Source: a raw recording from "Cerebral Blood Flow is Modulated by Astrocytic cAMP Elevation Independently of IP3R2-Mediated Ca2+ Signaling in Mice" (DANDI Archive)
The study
Astrocytes wrap the brain's blood vessels. The authors ask whether a rise in astrocyte cAMP changes vessel diameter, and whether that needs calcium release through IP3R2. They use a light-driven cAMP-making enzyme (bPAC) in mouse cortical astrocytes, with IP3R2 knockouts, startle and whisker stimulation as comparisons.

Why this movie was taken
It is one of several control-group recordings with 2 min of whisker stimulation, collected for comparison. Female C57BL/6j mouse, 12 weeks, ketamine-xylazine anaesthesia; somatosensory cortex from above, one-photon macroscope. Albumin-mScarlet labels blood plasma, so surface vessels are bright. Left: fluorescence. Right: smoothed change from the first 20 s (mid-grey none, white brighter, black dimmer; -5% to +5%). Bright lines along both walls of a vessel mean widening, dark lines narrowing; one bright and one dark wall is movement. Slow, even brightening of all vessels can come from background bleaching. 160 frames, 0 to 318 s, about 2 s apart, each averaging 10 raw frames. Small sideways shifts were corrected and broad brightness changes divided out. Stimulus start and scale are not recorded. The recording was not chosen for its content and may be uneventful.

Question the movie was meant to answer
Does the diameter of surface vessels change during a recording with whisker stimulation and, if so, in which vessels, when and in which direction?

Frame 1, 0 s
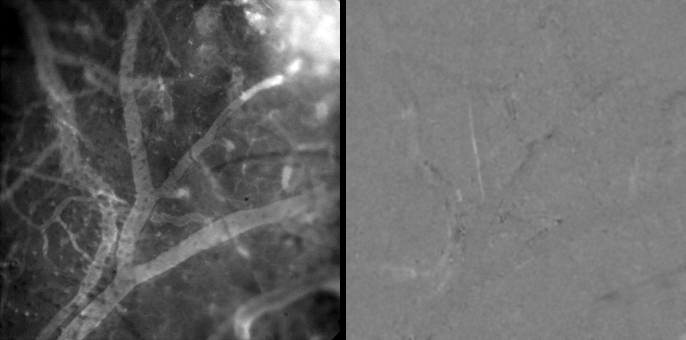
The pial vessels on the surface of the somatosensory cortex carry blood to and from the tissue below, and their plasma is filled with albumin-mScarlet, so the label outlines the lumen rather than the vessel wall. Arterioles set their diameter through a ring of smooth muscle. In other work, active neurons release nitric oxide, prostaglandins and potassium that relax this muscle, and the widening spreads upstream through the endothelium. Veins have little muscle and mostly follow pressure and flow. Astrocyte endfeet cover penetrating vessels and may adjust tone, which is why the study manipulates cAMP and IP3R2 calcium. This control animal should show what whisker input does by itself, although ketamine-xylazine can alter both resting tone and the response.

At present the network appears to be at rest. Broad branches converge on one trunk, beside which a second large vessel runs. The converging branches are possibly a vein, but flow direction and wall structure are not visible, so I leave the identities open. The change map is almost flat. The upright branch brightens along only one wall, and the oblique branch dims faintly. Without matched changes on both walls, these suggest slight movement or fluctuation within the baseline rather than a diameter change.

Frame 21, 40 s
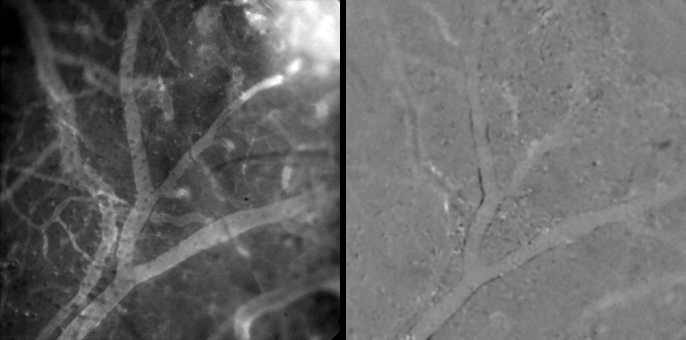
The converging branches fluctuate slightly in calibre rather than settling into a sustained response. Averaged over the tree, they are about 1.5% wider than baseline at 4 s, 3% narrower at 20 s, nearly back by 24-26 s and almost 4% narrower at 38 s. Both walls of the upright branch move, though unequally, and the other branches rise and fall with it, so this is a real change of width more than movement. Each frame blurs about 2 s, so single breaths are an unlikely cause. Slow vasomotion, in which smooth muscle contracts and relaxes, is probable if this tree is arterial; drifting pressure could shift a vein passively.

From about 26 s the lumens of this tree also brighten evenly, most clearly in the broad oblique branch. Without bright walls, this does not indicate widening; background bleaching is the likely cause.

The large neighbouring vessel shows patchy brightening along its edges and does not share the tree's fluctuation. Its lower stretch may be 2-3% wider near 40 s, but this is too uneven to call dilation. No coordinated dilation, and so no clear whisker response, is visible yet.

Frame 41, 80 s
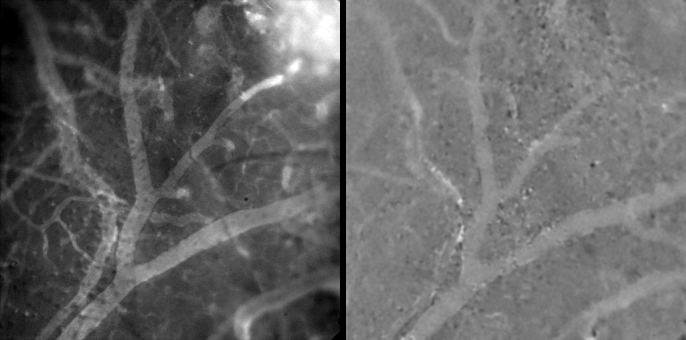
The converging branches dilate together, briefly and clearly. They stay slightly narrowed to 60-64 s, about 3% below baseline, then widen within about 6 s to 3% above it at 70 s and are back at baseline by 78-80 s. Thin bright lines flank both walls of the upright branch and trunk at 68-74 s and reach the stem, the oblique branch and the distal part of the slanted branch. The upright branch gains 5-8% from trough to peak, the far oblique branch under 2%.

Widening this fast across a whole tree suggests relaxing smooth muscle, which makes the tree more likely arterial than venous: in other work mouse pial arterioles fluctuate spontaneously while venules barely change [PMC12096159]. Whisker deflection widens cortical pial arterioles by about 6% on average [PMC8270975], so a whisker response is plausible. The stimulus time is not stored, though, and a large vasomotion cycle or a pressure change could look the same.

The large neighbouring vessel does not widen at 70 s. Its edge signal strengthens towards 80 s mainly along the wall facing the tree, which fits a slight shift better than dilation. The lumens of nearly all vessels brighten further and evenly, which fits background bleaching.

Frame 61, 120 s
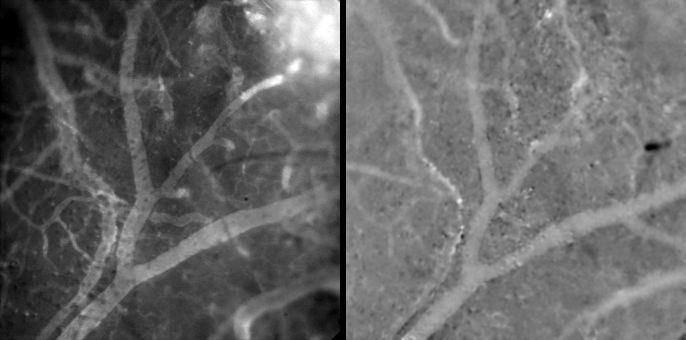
The converging branches settle from their dilation to slightly below baseline, while small vessels nearby undergo a shift in flow. The tree is about 1% narrow at 84-94 s, dips to 3% at 98 s, recovers at 104 s and then stays 2-3% narrow, so the dilation is not sustained.

Between 98 and 104 s, a thin vessel joining the slanted branch's distal end gains plasma signal and holds it through 120 s. In a vessel this thin, slight widening, more plasma or fewer light-absorbing red cells would look alike.

Above the broad oblique branch, the far part of a short segment brightens by 86 s, peaks near 94 s and fades by 100 s. The adjacent stretch, plasma-bright until then, loses its signal between 102 and 106 s and stays dark, with a faint tail toward the oblique branch. Red cells replacing plasma in a sluggish vessel could produce it, as could something moving above the cortex. The near coincidence with the thin vessel's gain suggests that flow is being redistributed.

The large neighbouring vessel's edge signal fluctuates and remains strongest facing the tree, so dilation is still unproven. The broad lumens continue their even brightening. With stimulus time unknown, none of this can be tied to the whiskers.

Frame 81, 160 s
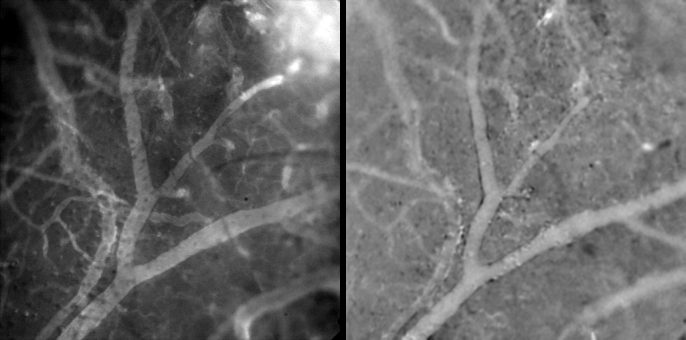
The converging branches narrow progressively, while the small side vessels above the broad oblique branch begin to switch their filling. The tree stays about 3% below baseline to 150 s, then reaches about 6% by 160 s. Dark lines flank the upright branch and trunk and both walls move inward, though unequally. A slow rise in muscle tone would fit an arterial tree; bleaching sharpens the lumens and may exaggerate the apparent size.

The side-vessel segment stays dark to 146 s, with a deepening tail beside a brighter strand. Plasma signal then fills the part nearest a thin tributary at 150-152 s, falls back at 154 s and returns at 158-160 s, while a dark remnant persists farther along. Confinement to the same branches makes something above the cortex less likely. Probably red-cell-rich and plasma-rich streams are shifting at a small junction, perhaps as tributary flow changes.

The large neighbouring vessel's edge signal waxes and wanes and is weaker at 160 s, which argues against sustained dilation. No further coordinated dilation follows the brief one near 70 s.

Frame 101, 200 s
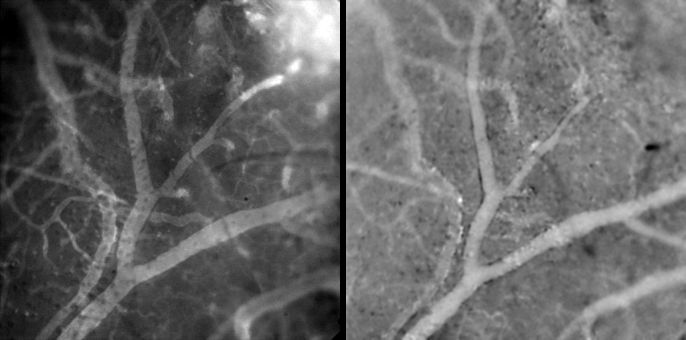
The converging branches partly relax, then constrict quickly. Their mean width recovers from about 7% below baseline at 168 s to less than 4% below at 176 s, falls to nearly 9% below by 192 s and regains part by 198 s. Dark walls are clearest near 194 s and reach the slanted branch. A 5% loss within 16 s across the tree is too fast for bleaching; returning muscle tone is the likely cause, with falling pressure as an alternative. The large neighbouring vessel hardly follows; its edge signal remains patchy and one-sided.

The junction of small vessels above the broad oblique branch keeps switching between plasma-rich and plasma-poor filling. The segment that held bright plasma at 160 s is dark by 162 s, bright again at 178-180 s, and dark from 182 to 200 s, changing within a frame or two. The thin tributary stays plasma-bright throughout, while the dark tail and the bright strand beside it run side by side toward the oblique branch. Probably two inflows with different red-cell content compete here, and small pressure differences decide which fills the segment. A red-cell aggregate shifting back and forth is an alternative.

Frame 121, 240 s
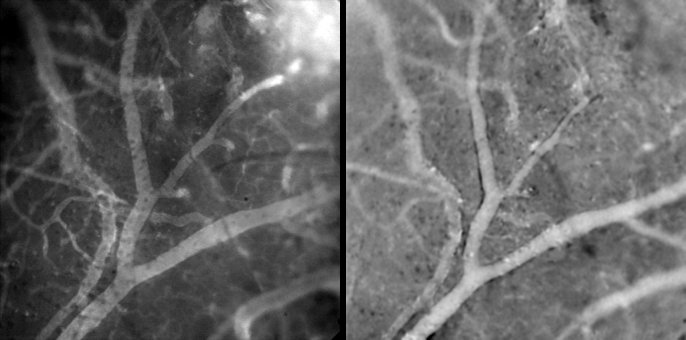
The small junction above the broad oblique branch switches back to plasma-rich filling. The segment stays dark to 214 s, though shrinking, and is bright from 218 s, apart from a lapse of one frame at 236 s when it turns dark again. The dark tail partly clears at the main switch, and the thread continuing away from the tree brightens. Loss of the dark segment together with part of its tail fits one red-cell-rich stream being displaced by plasma-rich inflow. A plug simply clearing is less likely, because the dark filling came back at 236 s and left within 2 s. The tributary, plasma-bright before, dims near 230 s and again by 240 s, so the inflow balance is probably still shifting.

The converging branches stay constricted, drifting from about 7% to 9% below baseline with small rises near 212 and 224 s. Dark walls along the upright branch and trunk become clearer by 240 s and extend along the slanted branch; they are unequal, but both walls have moved inward. The large neighbouring vessel loses much of its edge signal by 240 s, further weakening the case for sustained dilation. Even lumen brightening continues as before.

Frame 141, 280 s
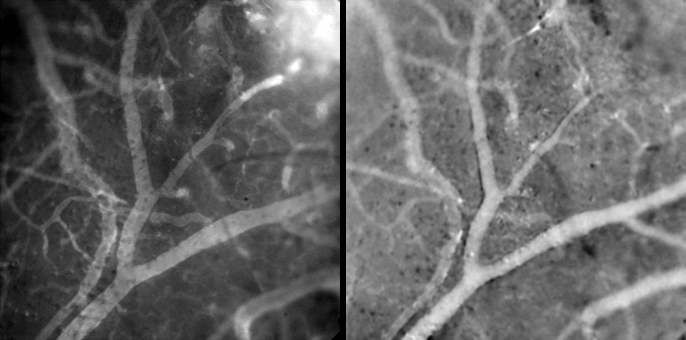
The small junction above the broad oblique branch returns to plasma-poor filling after more hesitation. The segment dims at 242 s, is bright at 246-250 s, turns dark at 252 s with its tail restored, flickers back toward plasma for one frame at 258 s, then stays dark until it begins to fade at 276-280 s. The thin tributary recovers its plasma signal from 246 s, and the strand beside the tail is brightest at 252-254 s, weakens, then partly returns. The repeated side-by-side pattern fits two inflows with different red-cell content. It does not identify the broad tree as a vein, because the strand may pass beneath the oblique branch and flow direction is not visible. A shifting red-cell aggregate remains possible.

The converging branches stay about 8-9% narrower than baseline through 274 s, with unequal dark walls, and relax by only about 1% near 276-280 s. Holding this level, rather than rebounding, suggests a changed resting tone more than another oscillation. The large neighbouring vessel shows only patchy edge signal. No coordinated dilation occurs here.

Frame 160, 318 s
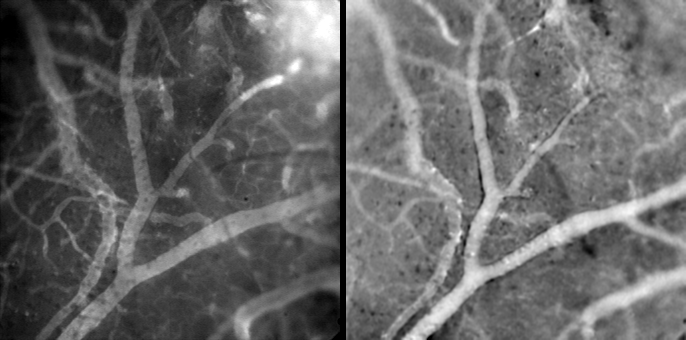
The small junction above the broad oblique branch now switches often. Its dark segment clears by 286 s, and a compact plasma-bright spot fills the meeting point at 290-292, 298 and 302-306 s, brightest at 306 s, but gives way to dark filling at 294-296 s and again at 308-310 s. By 318 s plasma signal runs evenly through the segment and the thread beyond, while the tributary and the dark tail fade. Probably the two inflows are close to balance, so small pressure changes tip the filling within seconds.

A small side vessel near the upright branch's distal end flashes plasma-bright along its length in one frame at 292 s and again at 318 s, so intermittent red-cell supply may not be unique to this junction.

The converging branches end at their narrowest, about 10% below baseline near 304 s and slightly wider at 316 s. Dark walls are clearest along the slanted branch at 318 s. Part of this figure may be the lumen profile changing as the background bleaches. The large neighbouring vessel keeps patchy edges, stronger facing the tree. Over the whole recording the tree dilated once, briefly, near 70 s and then narrowed; without stimulus timing neither change can be assigned to the whiskers.

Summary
Pial vessels feed and drain the cortex. Muscle sets arteriolar calibre, whereas veins follow pressure and flow more passively. Albumin-mScarlet labels plasma, so the movie reports lumen width and, in small vessels, local plasma and red-cell content.

The converging branches changed calibre together. They fluctuated by a few per cent to 64 s, dilated briefly with a peak at 70 s, returned to baseline by 80 s, and then narrowed, with a partial relaxation at 174-180 s, a quick constriction to 192 s and no recovery by the end. Such rapid, shared changes make the tree more likely arterial than venous. The large neighbouring vessel showed patchy, often one-sided edge brightening without clear widening.

Small vessels changed too. A thin vessel at the slanted branch's distal end gained plasma signal at 98-104 s and kept it. A junction above the broad oblique branch switched repeatedly between plasma-rich and plasma-poor filling from about 102 s to the end, probably as inflows shifted. Nearly all lumens brightened slowly and evenly, most likely because background fluorescence bleached.

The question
Yes, calibre changes. In the converging branches, mean width rises from about 3% below baseline at 60 s to 3% above it at 70 s and is back by 78-80 s; paired bright walls show this at 68-74 s in the upright branch, trunk and stem, and more weakly in the oblique and slanted branches. The same tree then narrows, to about 6% below baseline at 160 s, 9% at 192 s and 10% near 304 s. The narrowing is firm in the upright branch, trunk and slanted branch and smaller in the oblique branch. Its size is uncertain, because bleaching alters the lumen profile and apparent width also falls by up to 7% in vessels of other control recordings whose walls barely move. The large neighbouring vessel does not dilate at 70 s.

The dilation could be a brief whisker response, but the stimulus time is not stored. In two other control mice, vessels also changed abruptly at 62-72 s, though not always in the same direction, and a second recording from this mouse shows no such event. A shared stimulus onset near 60 s is therefore a guess. No dilation is sustained for 2 min, and a vasomotion cycle or pressure change cannot be excluded.

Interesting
1. The tree dilated within about 6 s and recovered within 10 s, while its neighbour did not. Relaxing arteriolar muscle could do this: whisker deflection widens pial arterioles by about 6% in other work [PMC8270975]. I am confident of the dilation and have low to moderate confidence in a whisker cause. Repeated stimuli with a recorded onset, blood pressure and flow direction would test it.

2. Junction filling reversed within seconds: plasma-bright at 150-152, 158-160, 178-180 and mostly 218-250 s, dark at 104-148, 162-176, 182-214 and mostly 252-274 s, and alternating after 286 s. Competing inflows with different red-cell content could produce this. I am confident of the switching and moderately confident of the cause; a moving cell aggregate is possible. Fast imaging with separately labelled red cells and plasma would distinguish them.

3. The tree constricted after the dilation, including a 5% loss between 176 and 192 s. Rising muscle tone, falling pressure or deepening anaesthesia could drive it. Confidence in the direction is high and in the cause low; tracking both walls alongside blood pressure and expired CO2, with unstimulated controls, would test it.

